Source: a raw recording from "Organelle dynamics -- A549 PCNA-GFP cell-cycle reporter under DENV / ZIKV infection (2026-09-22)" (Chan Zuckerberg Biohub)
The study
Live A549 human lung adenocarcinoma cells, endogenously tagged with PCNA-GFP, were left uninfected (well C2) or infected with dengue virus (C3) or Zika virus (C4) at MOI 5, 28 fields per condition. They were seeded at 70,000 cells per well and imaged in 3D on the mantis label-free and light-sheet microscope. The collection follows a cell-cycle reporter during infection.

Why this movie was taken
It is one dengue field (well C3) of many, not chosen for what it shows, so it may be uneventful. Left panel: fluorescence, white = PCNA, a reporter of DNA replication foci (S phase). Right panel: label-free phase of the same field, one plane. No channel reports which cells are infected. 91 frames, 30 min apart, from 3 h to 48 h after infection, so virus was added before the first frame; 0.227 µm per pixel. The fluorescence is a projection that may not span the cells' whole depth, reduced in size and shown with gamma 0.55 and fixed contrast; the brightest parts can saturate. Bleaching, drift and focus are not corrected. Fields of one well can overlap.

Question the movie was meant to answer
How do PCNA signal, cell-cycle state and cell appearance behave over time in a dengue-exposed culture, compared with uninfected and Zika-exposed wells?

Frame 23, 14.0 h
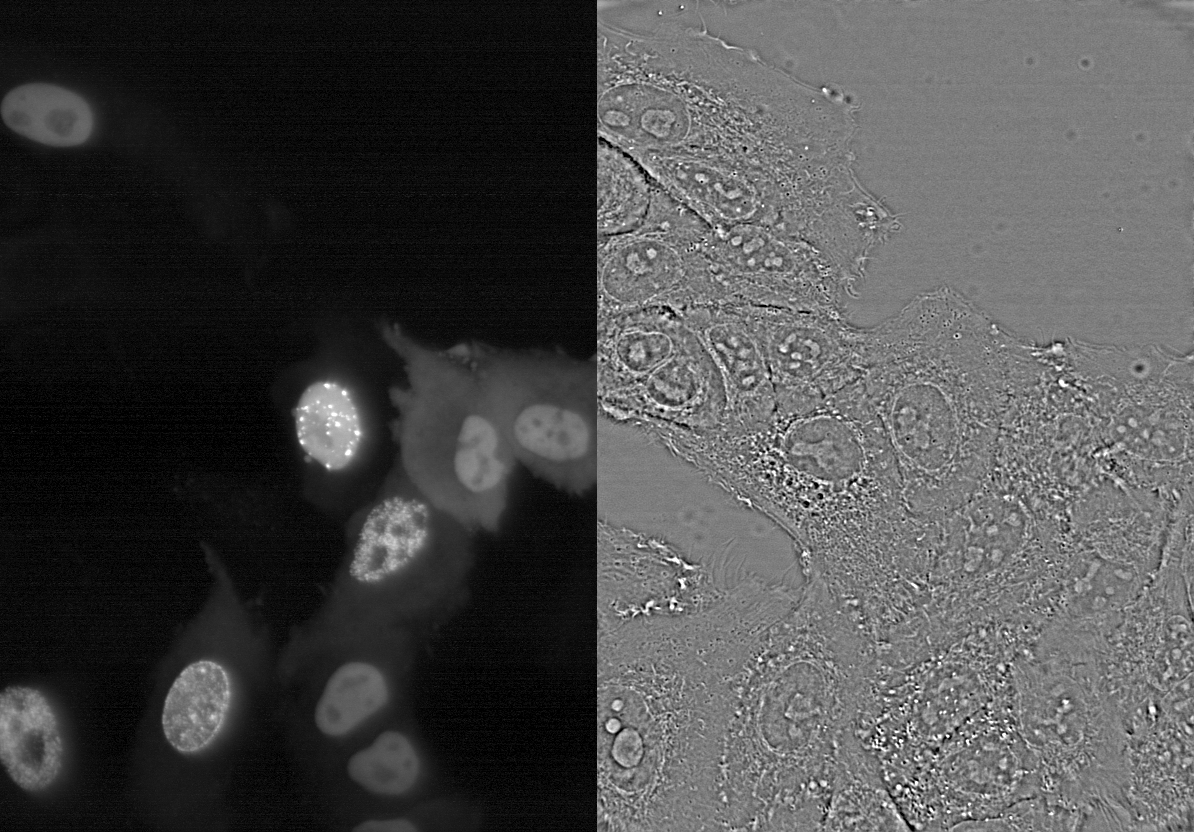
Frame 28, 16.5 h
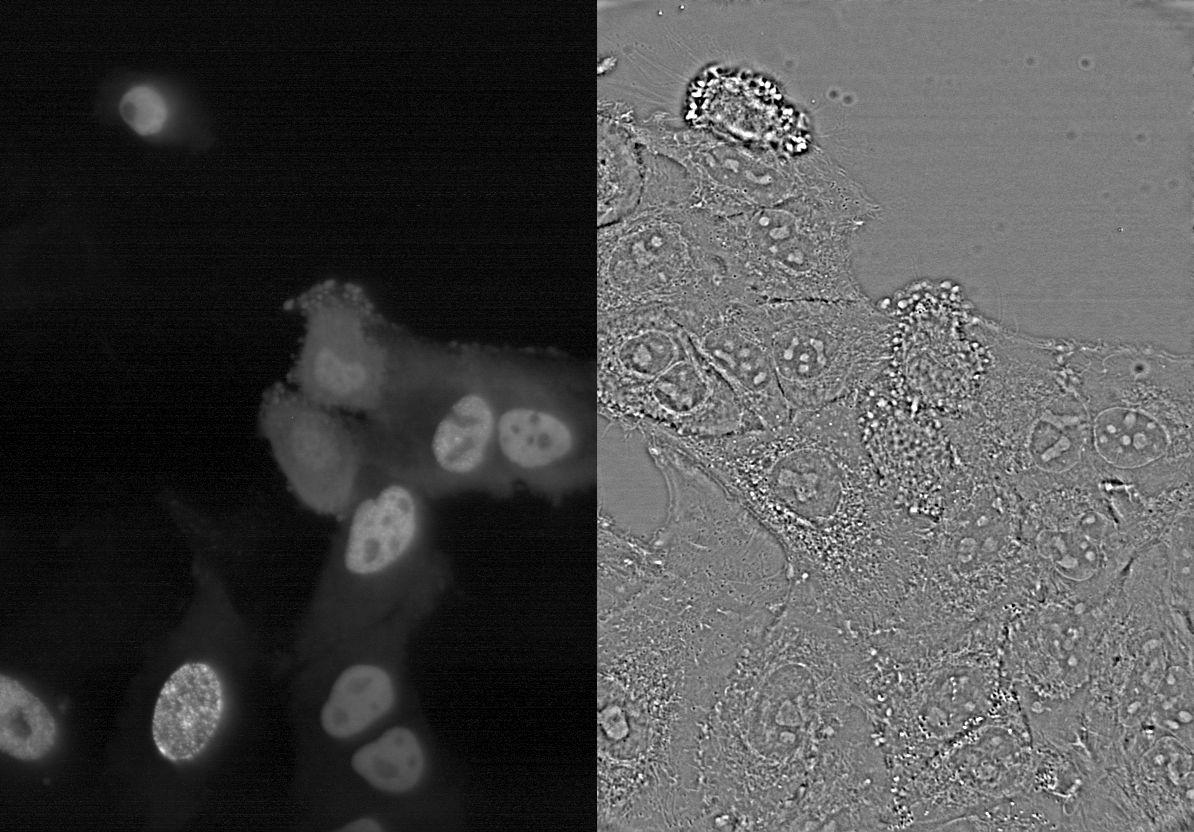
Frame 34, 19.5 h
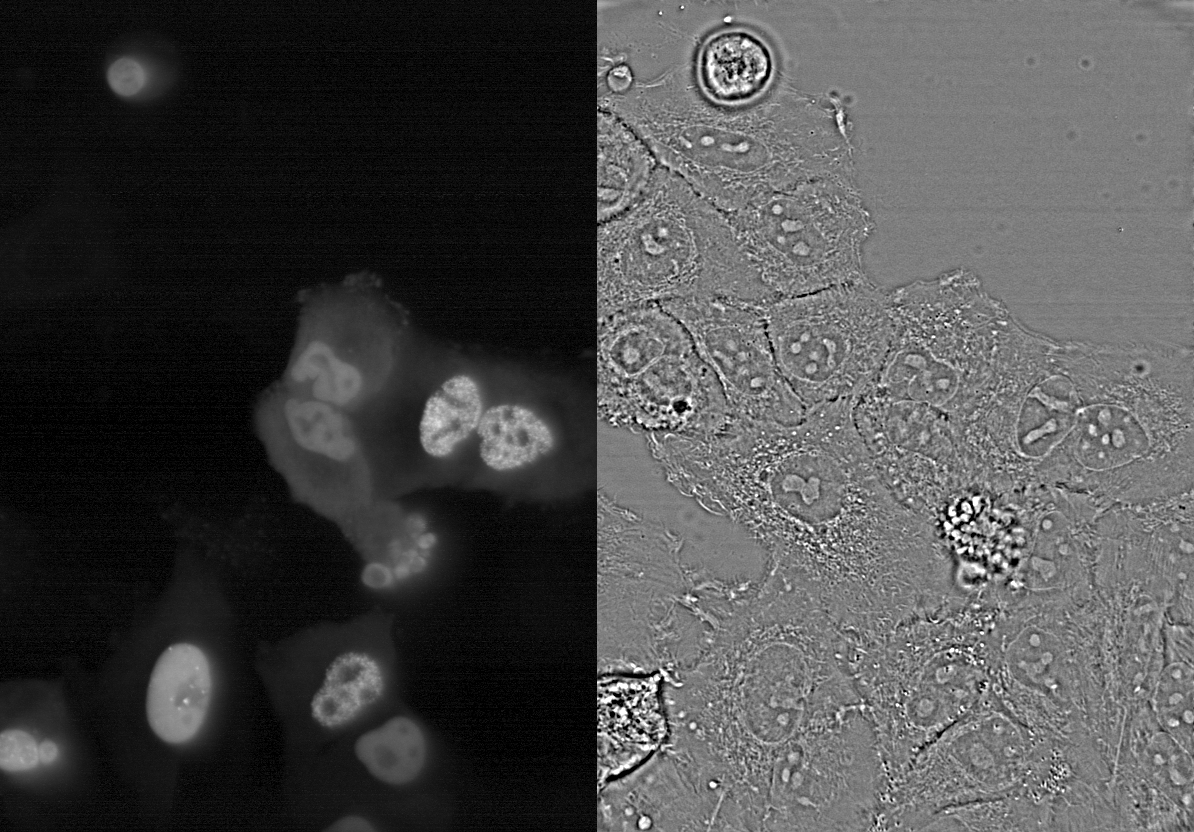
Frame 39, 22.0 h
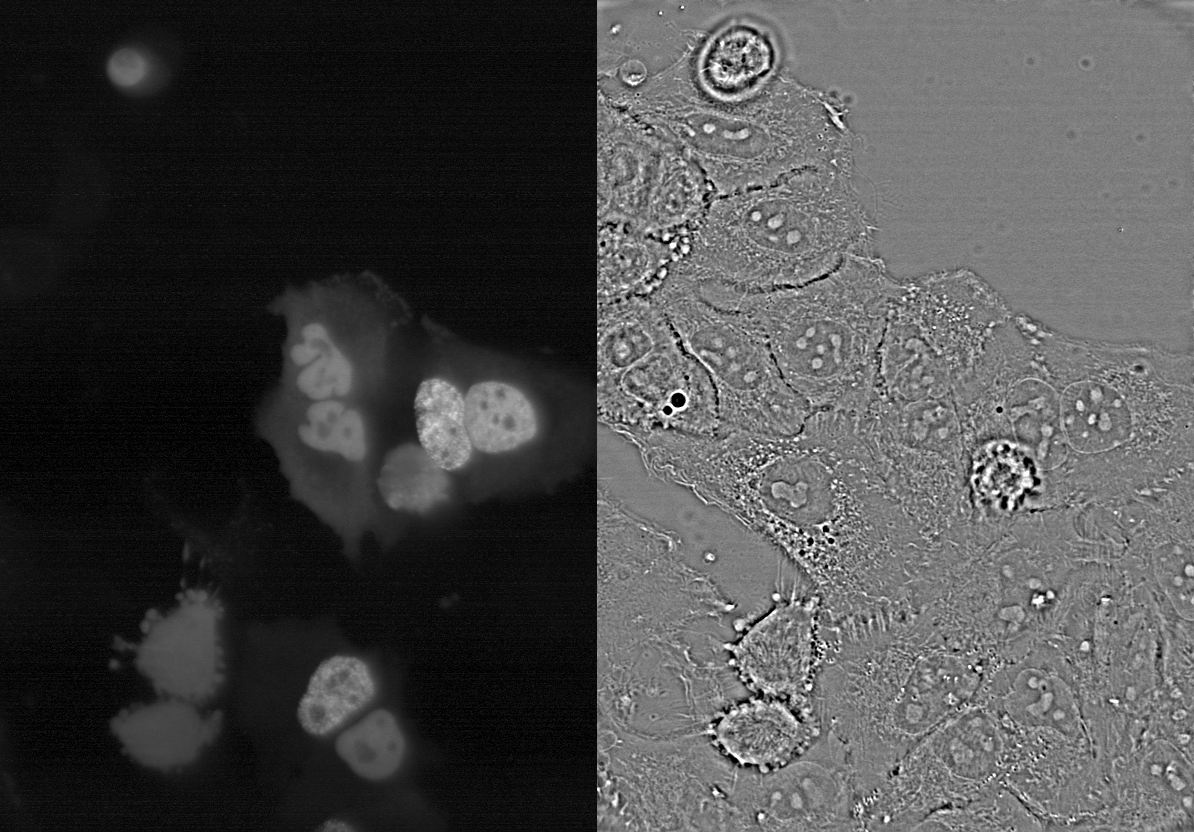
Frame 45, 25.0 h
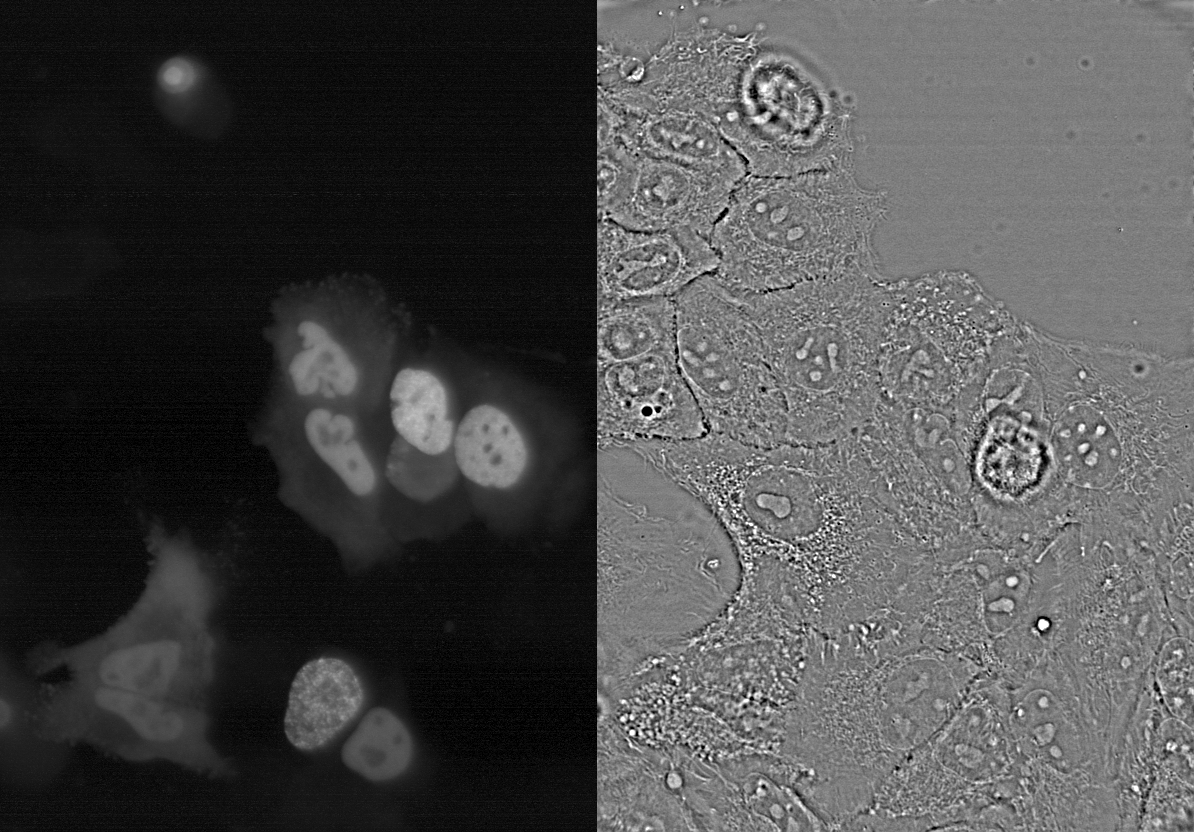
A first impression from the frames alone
PCNA foci load two or three times with no mitosis between, and both sisters reload together. Frames show that both sisters gain foci at 17-17.5 h and lose most of them by 22-23 h without a coarse late-S pattern. Both stay intact and undivided, then become finely focal again by about 33-33.5 h. One fragments at 34 h. The other turns diffuse by 41.5 h and shows faint foci again from 46 h. Other cells here divided 1-3 h after losing their foci. Inference: this is either an S phase that stalls and resumes, or repeated licensing without mitosis (an endocycle-like state) after an unusually short G1. Reloading in both sisters within about an hour suggests a timer or damage load inherited from the mother. The first recurrence is clear; the third episode is weak.

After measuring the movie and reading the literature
Replication foci fade and return without cell division
In two movies from one dengue-exposed well, 6 of 12 followed nuclei showed their DNA-replication spots fading and returning without a division between, against 0 of 18 nuclei in three uninfected movies; whether the virus causes it was not tested.

A cell normally shows PCNA foci in one unbroken period: fine in early S, coarse in late S, gone in G2, absent until it divides. What could not be tested comes first: these files hold no DNA-content, EdU or infection channel and no z-stacks, so neither DNA synthesis nor a viral cause was measured.

The sisters born at 12-12.5 h load PCNA at about 17 h, lose most foci by 22-22.5 h, and regain them at about 32.5-33.5 h with no mitosis. One fragments at 34 h. The other becomes diffuse at 41.5 h and shows weak foci at 46-47.5 h. The first reader's observation stands, with a limit: in its main gap the survivor's contrast stays above its G1 level, so the foci fade rather than vanish. Its sister does reach G1 level.

Across two fields of the dengue well, 6 of 12 nuclei with a complete focal episode regained foci without dividing, about four independent events; by a strict criterion, 3 of 12. None of 18 did in three uninfected movies, nor 5 in one Zika movie. Control nuclei usually divide soon after S, which shortens the time to see a return. Early loss of foci is less affected by this: 7 of 12 dengue, 2 of 5 Zika, 1 of 18 uninfected. A mild mid-S dip in one uninfected nucleus shows that small dips need no virus.

Projection could contribute: the rim is slightly softer in the survivor's main gap. It is as sharp as in the episodes in the later gap, nucleoli stay dark, and a neighbour keeps its foci. Display gamma was undone and frames were measured singly, so averaging is not the source.

I favour an interrupted single S phase (60%). The survivor's two main episodes total 13.5 h, near a normal S phase, and its area does not exceed the mother's G2 nucleus. Against this, one nucleus in the second dengue field has a 10 h, control-like first episode and then two more, and three of the six nuclei die as foci return, so re-replication (17%) and repair or pre-death PCNA (15%) remain open. "Unusually short G1" and an inherited timer are not supported.

The nearest work opened shows hydroxyurea removing PCNA reversibly within S phase. New here is spontaneous loss and return over hours in a dengue-exposed culture; a limited open-access search found no report of it. Stress-induced translation arrest is only a candidate cause. One well per condition is the main weakness; counting all 28 fields per well is the obvious next step.

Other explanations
1. Re-replication or endocycle, about 17%. For: return without mitosis; a 10 h, ratio-2.13 episode followed by two more in C_3_0017; survivor's fully diffuse 41.5-45 h gap. Against: no growth beyond the mother's G2 area; integrated PCNA flat or falling after episode 1; 1-1.5 h gaps.
2. Returning signal is repair or pre-death PCNA, about 15%. For: three of the six nuclei die during or just after the return (main sister, tracks 9, 11). Against: survivor's second episode lasts 8.5 h with foci resembling early/mid S.
3. Projection, depth or focus artefact, about 5%. For: slightly softer rim in the main gap; rim-focus correlation 0.47-0.57. Against: sharp rim in the later gap, dark nucleoli throughout, and cell 7 keeps foci while the sisters' fade.
4. Other or mixed states, about 3%.
Separate question, cause of the interruption: virus, well effect or light stress. No infection marker and one well per condition, so it cannot be tested. Imaging alone is disfavoured by 0 of 18 controls.
Inherited timer or damage: sisters agree, but so do ordinary sisters, and two unrelated nuclei in the field also do it; untested.

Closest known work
NEAREST: PMC11765805 (opened). Hydroxyurea removes PCNA from forks with a half-time of about 2 min; it returns within minutes of washout and cells complete the cycle. Same: PCNA leaves and returns within one S phase in live single cells. Left as new: spontaneous, undrugged loss and return, hours apart, sometimes repeated, in nuclei of a dengue-exposed culture.
PMC7366693 (opened): integrated stress response slows forks within 1 h, partly reversible; no live PCNA, no infection.
PMC10653888 (opened): DENV4, not ZIKV, arrests translation in A549 through PKR; DNA replication not measured; serotype here unknown.
PMC9093132 (opened): Zika, DNA damage and unscheduled mitosis in neural progenitors; passages read show no interrupted S phase.
PMC5464964, PMC3447815 (opened; passages only): live PCNA reporters; not seen to describe this.
PMC9937006 (not opened; abstract): coronavirus proteins and S arrest.

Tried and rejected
Saturation (none in either sister), global illumination change (cell 7 unaffected), tracking swaps (strips). Not counted as returns: C_3_0017 track 4's second rise and Zika track 27's late rise (death debris); C_3_0017 track 42 (weak rise as it leaves the frame); main track 45 (brief dip at 27.5-28 h to 0.06, then focal to about 47 h). Uninfected other6 track 18 dips in mid-S to 0.06 with foci still visible, then ramps: it is evidence that mild dips also occur without virus; it left the frame before S ended and is outside the 18. Control double episodes have a mitosis between, or are a mis-segmented neighbour (other6 track 36).

